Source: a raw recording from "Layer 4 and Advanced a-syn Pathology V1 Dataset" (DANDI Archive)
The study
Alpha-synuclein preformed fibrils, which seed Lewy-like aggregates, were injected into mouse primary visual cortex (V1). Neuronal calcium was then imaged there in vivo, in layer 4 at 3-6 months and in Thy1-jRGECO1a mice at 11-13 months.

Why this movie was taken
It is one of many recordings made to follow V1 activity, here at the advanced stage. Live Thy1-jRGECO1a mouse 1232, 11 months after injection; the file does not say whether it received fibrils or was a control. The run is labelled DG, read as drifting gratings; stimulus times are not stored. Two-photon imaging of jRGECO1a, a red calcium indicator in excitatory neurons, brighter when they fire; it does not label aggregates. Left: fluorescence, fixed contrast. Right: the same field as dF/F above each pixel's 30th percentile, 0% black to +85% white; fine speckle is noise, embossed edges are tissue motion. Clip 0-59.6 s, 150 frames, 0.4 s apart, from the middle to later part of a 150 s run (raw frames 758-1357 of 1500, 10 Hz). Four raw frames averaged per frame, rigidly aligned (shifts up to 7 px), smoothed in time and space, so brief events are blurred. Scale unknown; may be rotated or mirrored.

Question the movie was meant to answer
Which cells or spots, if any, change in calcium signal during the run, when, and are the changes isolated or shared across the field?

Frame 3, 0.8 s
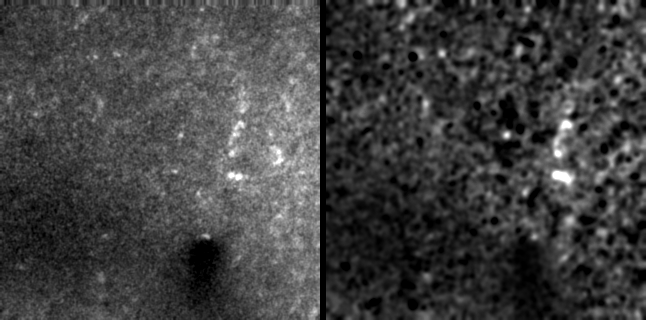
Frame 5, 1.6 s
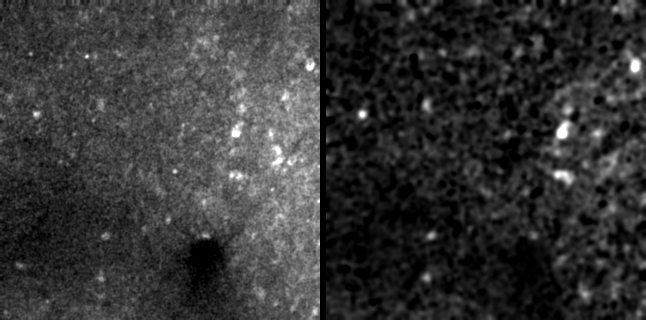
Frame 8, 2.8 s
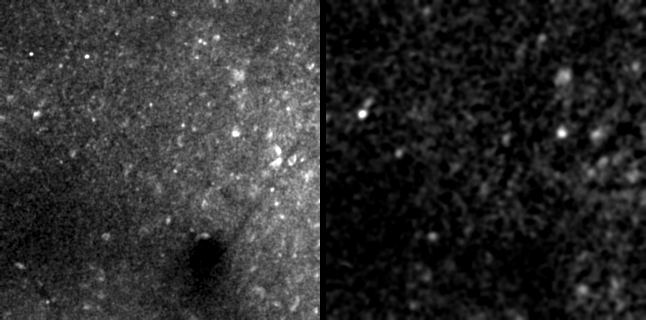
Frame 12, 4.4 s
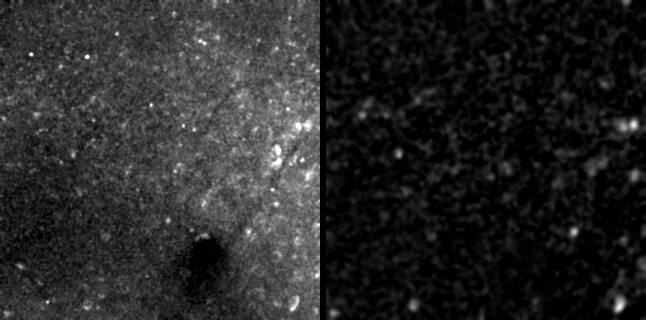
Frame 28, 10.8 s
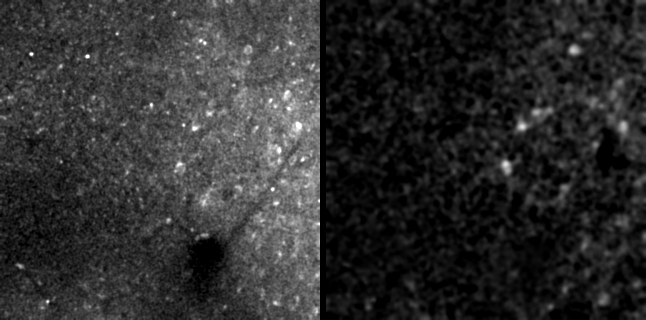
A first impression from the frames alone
One bead is active in all fifteen four-second cycles, when neuropil is low. The frames show the same spot raised at 4.8, 16.8, 25.2, 37.2, 40.8 and 49.2 s, often as one of the only signals in an otherwise dark dF/F field. The notes give fifteen rises from 0.8 to 57.2 s. Most of these come at stable depth, so focus cannot pace them. Known: excitatory V1 cells are usually orientation selective. If the grating changes each cycle, an element that answers every cycle is unusual. Inference: it could be a weakly tuned axonal bouton or dendrite, possibly thalamic, that responds to stimulus offset or to the blank. It could also show post-inhibitory rebound. The rises look weaker at 40.8 and 49.2 s than at 16.8 and 25.2 s, which hints at adaptation or weak tuning.

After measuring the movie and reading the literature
One V1 spot brightens every four-second cycle
In a mouse's visual cortex, one cell-sized spot brightened in all fifteen four-second cycles of a visual run, while none of 76 other active spots managed even thirteen, but why it does so could not be tested.

What could not be tested comes first. Stimulus triggers, grating identities and a blank run of this field are not available, and only 60 s of the run could be seen. Whether the spot responds to onset, offset or blank, whether it is untuned, and what kind of process it is remain inference.

What is seen is clear. One spot brightens in 15 of 15 four-second cycles. Given the same freedom to choose their best phase, none of 76 other active elements reaches 13 of 15, and the best reaches 10. Its fitted period is 4.012 s with 0.11 s scatter, and it persists in raw fluorescence. Motion and focus carry little four-second rhythm and 59 neighbouring structures do not share it. Division by background did not make it. Averaging four raw frames could fold a faster rhythm to this period, but attenuation makes that unlikely for a swing of about 40%; the raw 10 Hz data were not available. Cycles at the start, at 28.8 s, near 53 s and at the end have unreliable heights because depth or the whole field changed.

The period probably belongs to the stimulus. The field rhythm stands out in this clip (p 0.03) and in three of four other grating runs, is borderline in the fourth (p 0.053), and is absent from the one spontaneous run (p 0.86), which is from another mouse. The rhythm is small, about 3% here.

The spot lags neuropil by about 1.6 s of 4 s. 'When neuropil is low' is therefore approximate, and zero-lag correlation is only -0.08. If neuropil rises at grating onset, as it follows gratings in published work, an offset or blank response fits. Against certainty, run phases do not reveal onset and other elements are loosely locked. Onset drive stays open.

Repetition is limited. The bead could not be relocated. Weaker out-of-phase elements with shorter lags occur in the same mouse (5 and 1), and none in two other mice or the spontaneous run. Some reliability scores near 0.9 also arise at wrong periods, so those weaker cases carry little weight.

The patch is as large as other active patches, which favours a soma or thick dendrite over a bouton. The nearest paper opened, PMC7092962, already reports V1 neurons with high responses at all orientations. What remains new is a single, very reliable, out-of-phase example. Adaptation is not supported, and no link to alpha-synuclein can be tested.

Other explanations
Onset-driven, weakly tuned element, with neuropil late or offset-driven: about 0.3; not excluded, no triggers. || Tuned element with few grating conditions, or one dominant condition: about 0.15; against, 51 of 72 other elements had only 1-2 events, but the list of conditions is unknown. || Thalamic bouton or axon: under 0.1; active-patch diameter 7.5 px lies within 5.9-9.4 px of ten other patches (scale unknown), and the Thy1-jRGECO1a paper describes cortical L2/3 and L5 cells (PMC6181368). || Post-inhibitory rebound: cannot be separated from an offset response. || Focus, motion or neuropil-division artefact: under 0.03. || Aliasing by the 4-frame averaging of a faster rhythm: under 0.03; 0.4 s sampling could fold 2.25 or 2.75 Hz to 0.25 Hz, but averaging attenuates these about tenfold and the bead swings by roughly 40%, so an implausibly large fast signal would be needed (inference; raw 10 Hz not available). || Monitor light leak: under 0.02 for a local spot; not excluded as part of the small field rhythm. || Internal rhythm: under 0.05; shared period across grating runs argues against it. || Alpha-synuclein effect: untestable, injection status not recorded.

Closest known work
Nearest opened: PMC7092962 (passages): in mouse V1, deep and weakly responding neurons show high responses at all orientations. Same: excitement by many gratings. Different: this element is strong, out of phase with neuropil, and its grating identities are unknown. Left as new: one example of all-cycle, out-of-phase reliability, not a new kind. || PMC6181368 (passages): Thy1-jRGECO1a V1 cells under drifting gratings, tuned subsets, most following the 1 Hz grating; normal anaesthetised mice; no every-cycle out-of-phase cell in the passages read. || PMC5519560 (passages; abstract): V1 neuropil is strongly grating-modulated and more reliable than somata; here one local element is more reliable than the field. || PMC8918919 (passages): LGN axons have low selectivity in layer 4; bears only on the bouton rival. || PMC5955581 (passages): untuned V1 cells, but meaning unmodulated. || PMC8114876 (passages): reliability criteria in V1 surveys. || PMC6071196 (passages): decoding of V1 populations with blank intervals; no cell class like this. || PMC13585280 opened, no match for offset or suppressed. || PMC8643497 (passages): cortical activity after striatal fibril seeding, no matching visual result. || PMC6948932, not in the open collection. Offset-responsive and suppressed-by-contrast V1 cells are recalled from memory, not tested: my searches returned no direct report.

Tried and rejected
Neuropil division as the cause: rejected for the bead, which persists in raw signal; but in 677 39 of 199 ratio spots look reliable at 4 s, and the eight checked have raw phases closer to the field's, so those ratio spots are not counted as support. Looser reliability scans: at wrong periods (3.4-5.2 s) single elements reach 0.875-0.917 of cycles, and 0.80 at 4 s and 0.89 at 3.4 s in the spontaneous run, so a score near 0.9 alone is weak evidence; 15/15 plus raw amplitude is what separates the bead. Motion or focus: rejected. Repeated frames: none. Adaptation and even-odd alternation: not supported. Repeating grating sequence: no clear lag. Common stimulus phase from raw frame number: field phases 3.32, 1.81, 3.39, 2.73, 0.22 s, not constant. Same field in other runs: no match. (253,75) as the same axon: raw rhythm weak.

